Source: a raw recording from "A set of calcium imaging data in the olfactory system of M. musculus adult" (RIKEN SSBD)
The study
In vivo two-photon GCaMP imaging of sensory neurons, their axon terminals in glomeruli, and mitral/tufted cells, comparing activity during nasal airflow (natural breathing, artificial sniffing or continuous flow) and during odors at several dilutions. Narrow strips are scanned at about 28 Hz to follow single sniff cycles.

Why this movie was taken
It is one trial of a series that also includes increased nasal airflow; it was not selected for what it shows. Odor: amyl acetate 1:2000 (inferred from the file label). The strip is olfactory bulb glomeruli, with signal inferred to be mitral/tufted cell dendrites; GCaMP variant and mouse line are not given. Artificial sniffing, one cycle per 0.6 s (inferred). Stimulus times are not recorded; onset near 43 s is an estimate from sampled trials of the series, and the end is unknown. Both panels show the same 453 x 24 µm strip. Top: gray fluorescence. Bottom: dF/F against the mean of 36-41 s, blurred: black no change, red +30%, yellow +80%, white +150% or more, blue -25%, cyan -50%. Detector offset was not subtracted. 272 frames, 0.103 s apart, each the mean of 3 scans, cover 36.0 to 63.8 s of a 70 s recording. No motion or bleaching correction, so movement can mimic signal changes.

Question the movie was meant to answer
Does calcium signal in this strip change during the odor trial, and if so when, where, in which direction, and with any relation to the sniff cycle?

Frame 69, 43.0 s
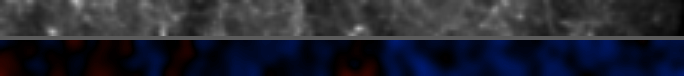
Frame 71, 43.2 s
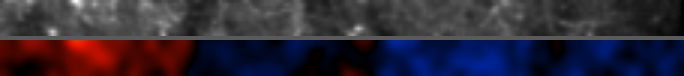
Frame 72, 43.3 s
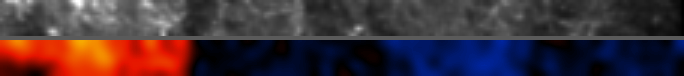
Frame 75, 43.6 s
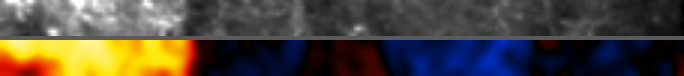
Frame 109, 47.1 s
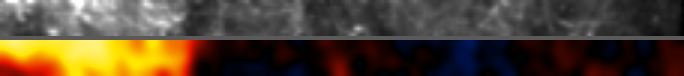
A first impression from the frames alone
One glomerulus-sized territory is lowered through the odor while its sniff rhythm continues, and the lowering begins before the flank responds. Seen: this territory has sharp edges on both sides, slides below its mean by 43.0-43.1 s, before the flank rises at 43.2 s, stays several percent low on average, and reaches an above-baseline crest at 55.4 s as the flank empties. Established: periglomerular and short-axon cells can inhibit glomeruli across distance. Inference: because the slide precedes visible excitation in this strip, the flank cannot have started it. A more sensitive glomerulus outside the strip, or a small airflow change at valve switching, could lower it first. The notes report from a companion trial that increased airflow excites this territory, so a fall in effective airflow is a serious rival to lateral inhibition.

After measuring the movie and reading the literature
Odor dims one glomerulus-sized patch of the bulb
In one odor trial, while an odor lit up one end of a strip of mouse olfactory bulb, a separate patch about 85-95 micrometres wide stayed about 9% dimmer for 11 s and its sniff-by-sniff pulses shrank by about 40%; its apparent early start is mostly an ordinary sniff trough.

One odor trial was available, with no repeat, blank, nasal pressure or receptor-terminal recording, so cause and repeatability are untested.

In that trial a patch of olfactory bulb 85-95 µm wide, the size of a glomerulus, dims while amyl acetate excites the far end of the strip. All 18 odor sniff cycles fall below every pre- and post-odor cycle; in the dim end 2 of 18 do, in the middle 3 of 18. The mean goes from -0.3 to -8.8 and back to +2.9%. Fine structure in the patch loses 23% of its contrast and recovers, while structure in the middle changes little, which argues against a focus change. Averaging, smoothing or the dF/F baseline cannot readily make an 11-s local fall; the gray panel shows it independently. Blood absorption cannot be excluded.

The 0.6 s beat keeps its phase but shrinks from 0.066 to 0.039 and recovers to 0.072; 7 of 9 odor windows lie below all controls. So "rhythm continues" holds for timing, not size. This is not unique to odor: after increased airflow ends, the same patch dims and its rhythm shrinks too.

The claim that lowering begins before the flank largely fails. At 43.09 s the patch stands at -11.6% here and at -12.6% in the airflow trial, where it then brightens. It is a scheduled sniff trough. A residual deficit does remain once the sniff waveform is removed, and it exceeds the pre-odor windows, which favours the first reader; but the middle and dim end share it, and similar dips occur later. The patch's large missing crest, at 43.3-43.6 s, follows the flank's rise at 43.19 s. The inference that the flank cannot be responsible therefore does not stand. A flow disturbance at valve switching may contribute to the first cycle.

A sustained airflow fall is disfavoured: the more airflow-sensitive dim end averaged +3% with near-normal beating, although its own odor response could hide a fall.

My reading, about 80%, is genuine odor-evoked suppression of an airflow-driven glomerulus; the mitral/tufted source is inferred. Its site is open. The nearest opened paper, PMC11908152, reports purely suppressed responses in 125 of 915 categorised glomeruli beside excited ones. PMC8059884 reports that such suppression nearly always accompanies reduced glutamate, which fits inhibition of receptor terminals or of the receptor neurons. The patch does not track the flank's decline within the odor, which gives the flank no positive support as sole driver.

What remains new is narrow: one airflow-excited patch whose sniff rhythm shrinks under odor without a phase change. The source paper, probably Iwata et al. 2017, was not available and may already plot it.

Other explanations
1) Lower effective airflow. For: the patch is airflow-excited (+34%); when airflow ended in the companion trial the patch fell and its rhythm shrank as it does here; the deficit before 43.1 s is shared by middle and dim end. Against for the sustained effect: the dim end is more airflow-sensitive (+67%) yet averaged +3.0% with amplitude 0.053 versus 0.056 pre (p 0.22 against pre+post), whereas patch, dim end and flank all fell together in the companion. Weak point: the dim end may hide a fall under its own odor response, and 2/18 of its cycles and 2/9 amplitude windows were low. About 14% for the sustained lowering; about 40% for the first weak cycle.
2) Suppression at the receptor neurons (inverse agonism or less mechanosensory drive). For: smaller rhythm, unchanged phase. Against: no terminal recording. About 37%.
3) A more sensitive glomerulus outside the strip starting the lowering earlier. Not needed once the trough and shared deficit are counted; not excluded. About 10%, within the inhibition share.
4) Motion, focus, bleaching, detector undershoot. Against: mean shifts at most 0.14 px in the odor trial (0.19 in airflow), middle structure correlation 0.955 to 0.949 and unrelated to patch brightness (r -0.21), recovery, no undershoot in the middle. Against me: within-patch correlation fell 0.951 to 0.917 and follows brightness (r 0.57), as dimming alone would also give. About 3%.
5) Blood absorption: no reference channel. About 3%.

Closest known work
NEAREST: PMC11908152 (opened): MT glomeruli in awake mice, isoamyl acetate among the odors; 125 of 915 categorised glomeruli show purely decreasing responses, beside excited ones in the same field, and suppression scales with excitation. Same: odor suppression confined to a glomerulus. Left as new here: only the pairing, in one glomerulus, of airflow excitation with odor suppression and a smaller sniff rhythm at fixed phase.
PMC8059884 (opened at passages): suppressed MT calcium is nearly always accompanied by suppressed glutamate; differs in not comparing with an airflow step.
PMC6597857 (opened at passages): artificial inhalation at 0.25 Hz; suppression in 8/93 MC and 5/240 sTC responses and dependent on baseline; cites more at 2 Hz (Economo 2016, not opened).
PMC13116878 (opened at passages): airflow contributes to basal glomerular activity, allowing graded odor decreases ("Inhibited-glomeruli", cited); differs: awake, slow ratio imaging.
PMC7335155 (opened at passages): OSN antagonism; inhibitory responses more easily detected in glomeruli than somata; cites Inagaki 2020 (not opened). Differs: mixtures.
PMC3610170 (opened at passages) and PMC4219419 (opened, no matching words): no closer match. PMC6367436 (abstract only): lateral inhibition from a few surrounding glomeruli.

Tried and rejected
Head start: companion trial at the same sniff phase and fitted sniff waveform; mostly a scheduled trough with a small shared residual. Sustained airflow fall: disfavoured by the dim end, not excluded. Motion/focus: registration and structure in the unresponsive middle (a first attempt in a check failed on a library argument). Saturation: 0.06% of pixels. Phase shift in patch: none, while the same fit detects the flank's change from 0.32-0.37 to 0.20 s. Dependence on the flank within the odor: not seen.
DATA PROCESSING: averaging 3 scans slightly lowers rhythm amplitude but equally before, during and after; smoothing and blur could soften borders but not create an 11-s local fall; the fixed-contrast gray panel does not depend on the dF/F baseline, and the bottom panel agrees (blue minus red 9.0, 59.4, -10.7). Excerpting at 36-63.8 s leaves only 11 control cycles and hides slower drift. The unsubtracted detector offset alters percentages. The strip sees only a slice of each glomerulus, so neighbours are unknown.

